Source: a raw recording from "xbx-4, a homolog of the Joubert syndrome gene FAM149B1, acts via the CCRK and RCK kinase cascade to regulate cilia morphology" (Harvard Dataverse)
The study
The authors examine XBX-4, the worm homolog of the Joubert syndrome protein FAM149B1, in sensory cilia, comparing wild type with mutants of dyf-18 (DYF-18 is the worm CCRK kinase). The collection holds GFP time-lapses of amphid, phasmid and AWA cilia made for kymographs and particle velocities. All recordings are included, also those filed as not moving or discarded, so movement should not be assumed.

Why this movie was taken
It is one of several dyf-18 mutant recordings of phasmid cilia, in the tail of a live worm. Grey is XBX-4::GFP (xbx-4 promoter and tag order inferred from the file name); dendrites and tissue autofluorescence may also appear. Single plane, one channel, 512 x 512 px, 0.133 µm per pixel; 251 frames 0.302 s apart, 0 to 75.5 s, each the mean of 3 raw frames. No stimulus is recorded; age, immobilisation and orientation are unknown. Light smoothing, fixed contrast with gamma 0.5 (brightest spots may clip), no bleach correction. The stack was probably motion-aligned, so moving black edges and whole-image jumps or rotations can be artefacts.

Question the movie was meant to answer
How is XBX-4::GFP distributed in phasmid cilia of a dyf-18 mutant, and do any GFP particles move along them, and if so in which direction and how fast?

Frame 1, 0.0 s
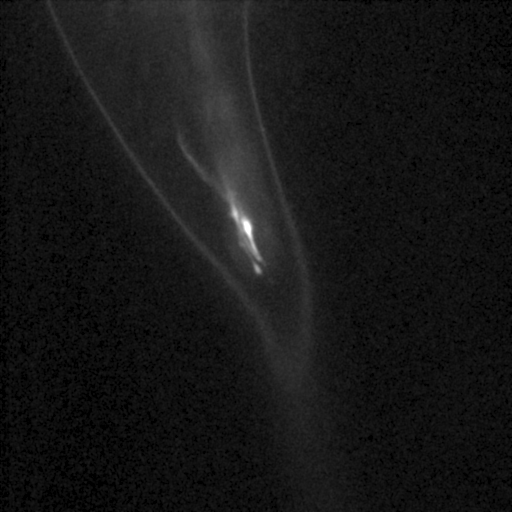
The phasmid neurons PHA and PHB sense chemicals in the worm's tail. On each side, their dendrites run posteriorly and each ends in a cilium, bundled in a channel of sheath and socket glia. In normal cilia, intraflagellar transport (IFT) supplies and recycles material: kinesin-2 motors carry trains from base to tip along axonemal microtubules, and dynein-2 returns them. From other work, the CCRK kinase DYF-18 acts with the MAK-like kinase DYF-5 to control cilium length and IFT motor behaviour. This recording asks where XBX-4::GFP sits without normal DYF-18, and whether any of it travels.

At the start, XBX-4::GFP is concentrated in a ciliary bundle about 10 µm long, while a dendrite approaching from the anterior is only faintly labelled, so the protein is strongly enriched toward the ciliary end. Within the bundle it is uneven. One process carries an intense swelling, probably at or near its ciliary base, tapering posteriorly; a neighbouring one has a smaller anterior focus, a dim middle and a bright spot at its posterior end, possibly accumulation at a tip. Overlap in one focal plane leaves these assignments tentative. The swellings could be stalled cargo, a normal basal pool or altered cilium shape; a single frame cannot show transport.

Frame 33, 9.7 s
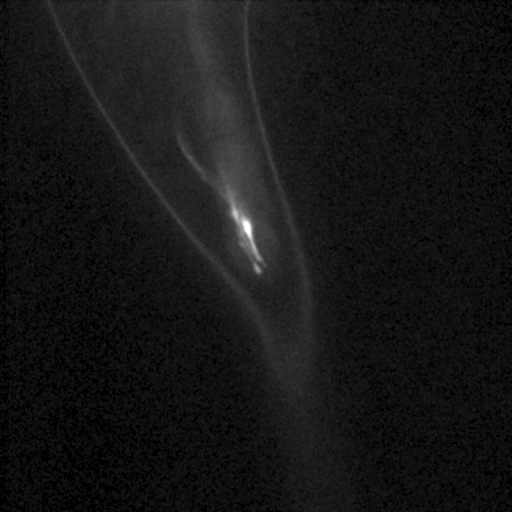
XBX-4::GFP keeps nearly the same distribution for these ten seconds: the intense swelling, the smaller anterior focus and the posterior spot all hold their places, and the dendrite stays faint. From other work, the two IFT kinesins in worm cilia move at about 0.5 and 1.3 µm/s (PMC9454703), so a train could cover much of this bundle in the interval. The large accumulations are therefore not trains in transit but lasting pools, either anchored or refilled as fast as they empty. Steady brightness cannot separate these. A pool at the ciliary base would not be abnormal in itself, because IFT proteins in normal PHA and PHB cilia also peak there (PMC11970479).

The brighter process stays equally bright along its posterior part; only its faintest end may gain about a tenth, no more than focus or flicker would give. Followed frame by frame, every 0.3 s, neither process shows a particle crossing toward tip or base, and a train carrying a tenth of the local signal should have stood out. Dimmer trains, or trains hidden by the saturated swelling, remain possible.

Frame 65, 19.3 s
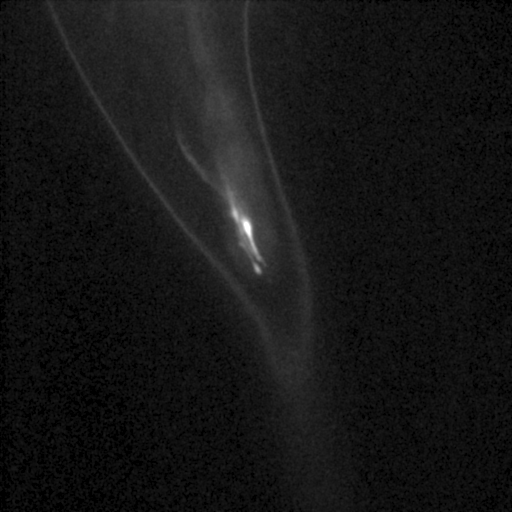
XBX-4::GFP again stays where it was. The intense swelling, the smaller anterior focus and the posterior spot keep their positions; the anterior focus and dendrite fade slowly, by about 10–15% since the start, as bleaching or a slight focus drift would produce. The brighter process is not filling toward its end: near 18–20 s that end is about 15% dimmer in place, without a matching signal travelling away from it.

Almost 20 s of stability narrows the explanations somewhat. Small soluble proteins in other cilia spread over several micrometres within seconds, so a free excess of XBX-4 should have begun to even out. The pools are therefore probably bound, continually replenished, or simply wider parts of the process that hold more protein at the same concentration. Bleaching and recovery could distinguish these; this recording cannot. No particle can be followed in either direction from one 0.3 s frame to the next, although very dim trains could still be missed.

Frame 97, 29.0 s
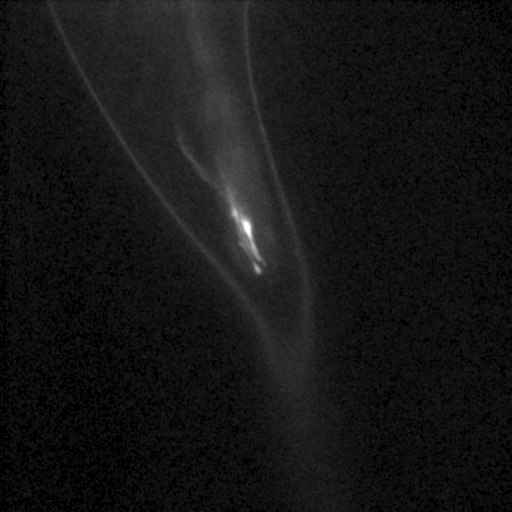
XBX-4::GFP stays in the same pools, but the two ends of the bundle drift slowly apart in brightness. The posterior spot is now about 10–15% brighter than near 10 s, while the anterior focus and the dendrite are about 15–20% fainter than at the start. Nothing is seen to travel between them and the dim stretch before the spot does not fill. A slow tilt, bringing the posterior end toward focus and the anterior end out of it, together with bleaching, explains this more simply than delivery.

The posterior spot still matters. Loss of DYF-5-type kinases lengthens cilia and lets IFT material build up, for example at tips (PMC9454703), which suggests faulty turnaround. If this spot is a tip, its small gain could in principle be slow build-up, but the opposite trend at the anterior end, where focus should act in reverse, makes that weak evidence. Whether losing DYF-18 caused the spot cannot be read from one worm. No particle can be followed in either direction at 0.3 s steps, though very dim trains remain possible.

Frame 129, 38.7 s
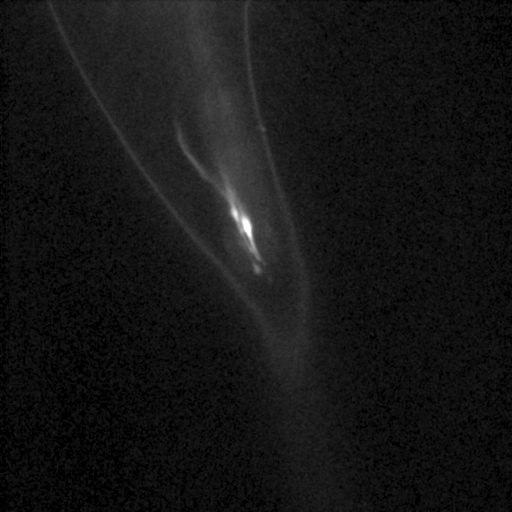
The worm's tail probably tilted or shifted slightly in depth, exposing a different slice of the same XBX-4::GFP distribution. Between about 34 and 35 s, the dendrite sharpens and can be followed farther anteriorly, the anterior focus brightens by about half, the intense swelling looks about a third larger, and the posterior spot loses nearly half its brightness, while the side of the neighbouring process also dims. These then stay nearly steady. Transport would more likely send a signal along the process, whereas distant parts changed together within about 1 s, so the dimmer spot is not evidence of XBX-4 leaving a tip.

The new view shows that the dendrite carries more XBX-4 than it first seemed, though still much less than the bundle, and its slow weakening before 34 s was probably partly focus too. A speck about 2 µm beyond the posterior spot, barely traceable before, is now clearer and stays put for over 3 s, slower than expected for a travelling train. It may be a thin ciliary end near focus, so the posterior spot need not mark the end of the bundle. No particle can be followed in either direction.

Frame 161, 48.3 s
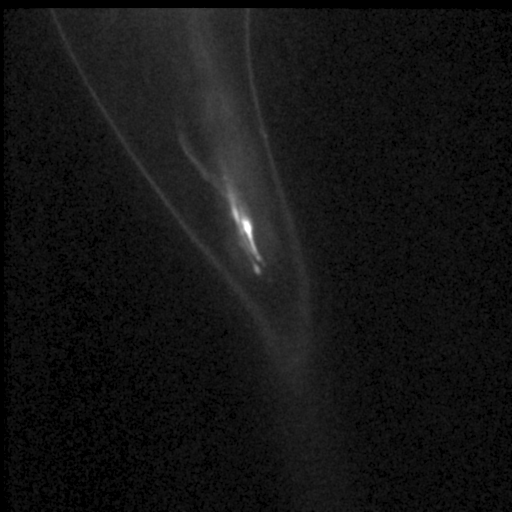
The worm's tail moves again, and XBX-4::GFP shows no transport that can be separated from that movement. Two brief jolts of about half a micrometre at 41–42 s leave the pattern intact. From about 46 s a slower, larger shift begins: by 48.3 s, the dendrite is fainter, the smaller anterior focus is dimmer and drawn out, and the posterior spot is clearer. This partly reverses the change near 34 s, supporting a focus change over XBX-4 leaving the anterior focus to refill a tip. A landmark on the body wall also moves almost 1 µm posteriorly relative to the cilia, so the internal tissue may be sliding or tilting slightly, perhaps through a small muscle contraction.

The intense swelling shrinks back too, losing most of the extra area it gained near 34 s, so even this thick, bright pool follows focus, and clipping hides how much its centre changes. The speck beyond the posterior spot stays in its place and is only just visible; it is more likely a fixed structure near the focal limit than a particle. No train can be followed in either direction, but the jolts make this stretch a weaker test than the quiet first half.

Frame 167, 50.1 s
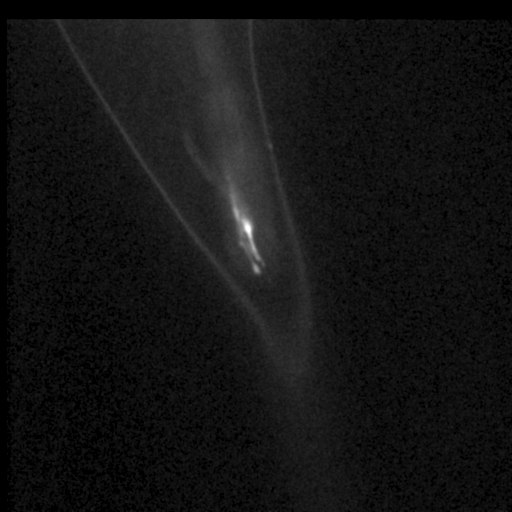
The worm's tail is still moving, and this brings the second phasmid process back into view without revealing XBX-4 transport. Over less than 2 s, the dendrite fades and blurs and the intense swelling loses about a third of its apparent area, while the neighbouring process becomes traceable again from beside the swelling to the posterior spot, which also strengthens. The small bead about 4 µm anterior to that spot, present faintly until the shift near 34 s, regains its earlier brightness in place rather than travelling there. Opposite changes along the bundle fit tilt through the focal plane better than delivery of XBX-4 from the swelling.

The body-wall landmark shifts about 1.4 µm posteriorly relative to the cilia in these 1.8 s, continuing the earlier displacement. Muscle contraction may be pulling internal tissue forward against the cuticle, though rolling could look similar. The middle of the process returns to the level it had at the start, still about half as bright as the spot or less, so it is a real low stretch that focus had dimmed further, not a gap being filled. The bead could be bound protein or a local widening; no train is distinguishable in either direction.

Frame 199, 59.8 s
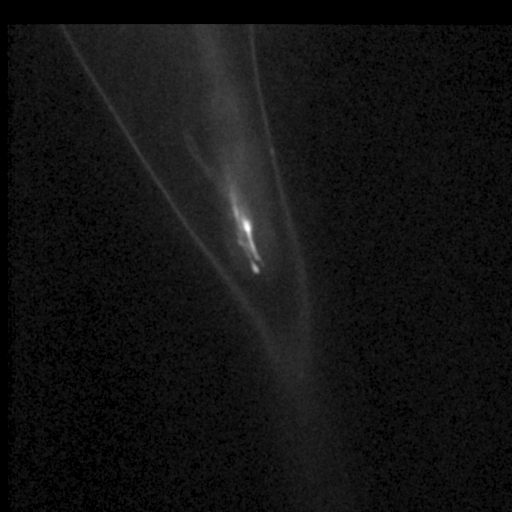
The worm's tail settles after its rapid shift, and XBX-4::GFP again holds a fixed pattern in the phasmid bundle. The second process stays visible from beside the intense swelling to the posterior spot, and the bead keeps its place between them. At even 0.5 µm/s, a train would have covered the roughly 4 µm from bead to spot in this time, so the bead is probably bound XBX-4 or a local widening of the process. The spot gains about a fifth, mostly while the tail is still moving in the first 2 s, and then changes little, so focus explains it better than build-up. The swelling and anterior focus also stop dimming once movement ends, which makes real loss of protein unlikely.

The body-wall landmark slips posteriorly by another 0.9 µm relative to the cilia, nearly all of it within about 3 s, as though the contraction or roll is ending. The dendrite remains faint and blurred; any double edge could come from defocus and does not show the PHA and PHB dendrites separately. No particle can be followed in either direction; dim, fast trains are still not excluded.

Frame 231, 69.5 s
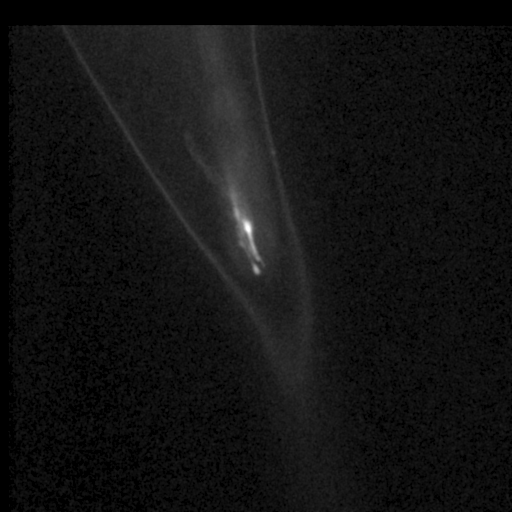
XBX-4::GFP keeps its fixed pattern now that the worm's tail is almost still. The body-wall landmark moves only about 0.1–0.2 µm relative to the cilia, with a few tiny jolts at 62–65 s, so the contraction or roll has essentially ended. With little tissue motion left to mask transport, the intense swelling, the smaller anterior focus and the posterior spot still stay in place and change by only a few per cent.

The small bead stays put too, though it stands out less; nearly 20 s in one place makes it a lasting local pool or widening, not a moving train. The dendrite reads as one faint, curved thread.

This phasmid bundle therefore holds XBX-4 in stable, uneven pools without normal DYF-18. Followed every 0.3 s along the posterior part of both processes, no particle can be traced in either direction, so no speed can be given. A train carrying a tenth of the local signal would usually have shown, with fast return toward the base tested least well; dimmer trains remain possible.

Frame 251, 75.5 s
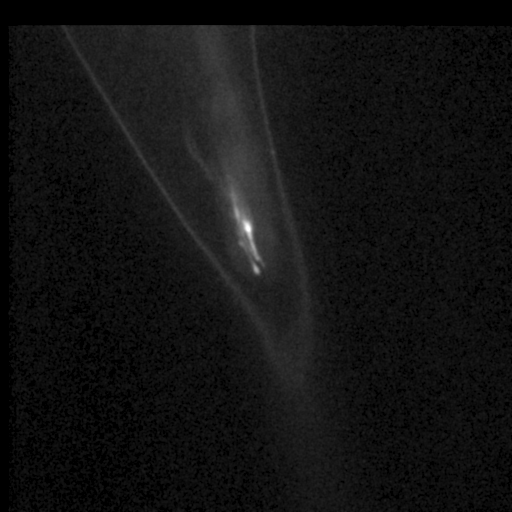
XBX-4::GFP ends the recording in the same uneven pattern. The intense swelling, its posterior process and the neighbouring process's posterior spot hold their places over these last 6 s, and the body wall barely shifts relative to them. The side bead and the gap between the two processes look slightly clearer again. The bead's fading at 69.5 s was therefore probably a small focus change, not loss of protein.

After 75 s, every main pool is still where it began. The anterior focus is nearly half as bright as at the start and the swelling looks nearly half as large, but both drops came with the tail movement and stopped when it stopped, so they do not show XBX-4 being carried away. The posterior spot ends close to its starting brightness. This favours XBX-4 that is bound, steadily replenished or held in wider parts of the processes. No particle can be followed toward tip or base, so the movie gives no direction or speed, and very dim trains remain possible. Whether loss of DYF-18 causes this pattern needs matched wild-type recordings.

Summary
Phasmid sensory neurons supply their cilia through dendrites, and IFT normally moves cargo between ciliary base and tip. In this dyf-18 mutant, XBX-4::GFP is strongly enriched in a ciliary bundle of roughly 10 µm and faint in the dendrite. One process carries an intense swelling, probably near its base. Its neighbour has a smaller anterior focus, a side bead and a bright posterior spot, possibly a tip. Normal IFT proteins also peak at the bases of PHA and PHB cilia (PMC11970479), so basal pools alone are not abnormal.

From 0 to 34 s the pattern held, with a slow drift: the posterior spot gained about a tenth while the anterior focus and dendrite faded by 15–20%, as slight tilt and bleaching would give. Between 34 and 35 s, separate parts of the bundle and dendrite changed together, as expected if tissue shifted through focus. After small jolts at 41–42 s, the bundle and body wall slid past each other between about 46 and 53 s, and the focus change reversed. The bead was present at the start, dimmed from 34 to 46 s and returned. The swelling and anterior focus ended dimmer or smaller, but fell only during the movement and then stayed level, so focus is likelier than real loss. All pools kept their places to 75.5 s, consistent with bound or replenished protein.

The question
The movie answers this partly. Distribution is fairly clear: XBX-4 sits mainly in the ciliary bundle, in uneven pools along at least two processes, with little in the dendrite, both before and after the tail moves. Which spots are true bases or tips remains tentative without a ciliary marker.

Movement: none was found. At the full 0.3 s rate, no particle could be followed toward tip or base along the posterior part of either process in the quiet stretches (0–34 and 52–75.5 s), so no direction or speed can be given. Simulated trains carrying a tenth of the local signal were nearly always recovered there, less well for fast return toward the base. Dimmer trains, trains inside the saturated swelling, and anything during the tail movements could be missed. Of two wild-type recordings, one gave a weak net drift toward the tip near 1 µm/s and the other none, so absence here cannot yet be blamed on dyf-18.

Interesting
1. The neighbouring processes carry XBX-4 differently: one mostly in its swelling, the other with a strong posterior spot. Two wild-type and three other dyf-18 recordings taper without a comparable separate spot, so it is not a constant result of losing DYF-18. It may be a variable tip accumulation, a bulge, or a cilium lying differently in focus. Confidence is moderate that it is real, low about its cause. Cell-specific markers with z-stacks in wild type and mutant would test this.

2. The bundle ends about 3 µm farther anterior relative to a body-wall landmark. The shifting image border nearly matches the landmark's shift, so the cilia probably moved while the cuticle stayed almost still. Muscle contraction, perhaps from the defecation cycle, could pull them; rolling is an alternative. Confidence is moderate for sliding, low for its cause. Unaligned imaging with muscle calcium and glial markers would test this.

3. The side bead persists about 4 µm before the posterior spot. It could be bound XBX-4, a local bulge or the end of another process. Confidence is high that it lasts, low about its identity. Membrane and axoneme markers, photobleaching or electron microscopy could distinguish these.

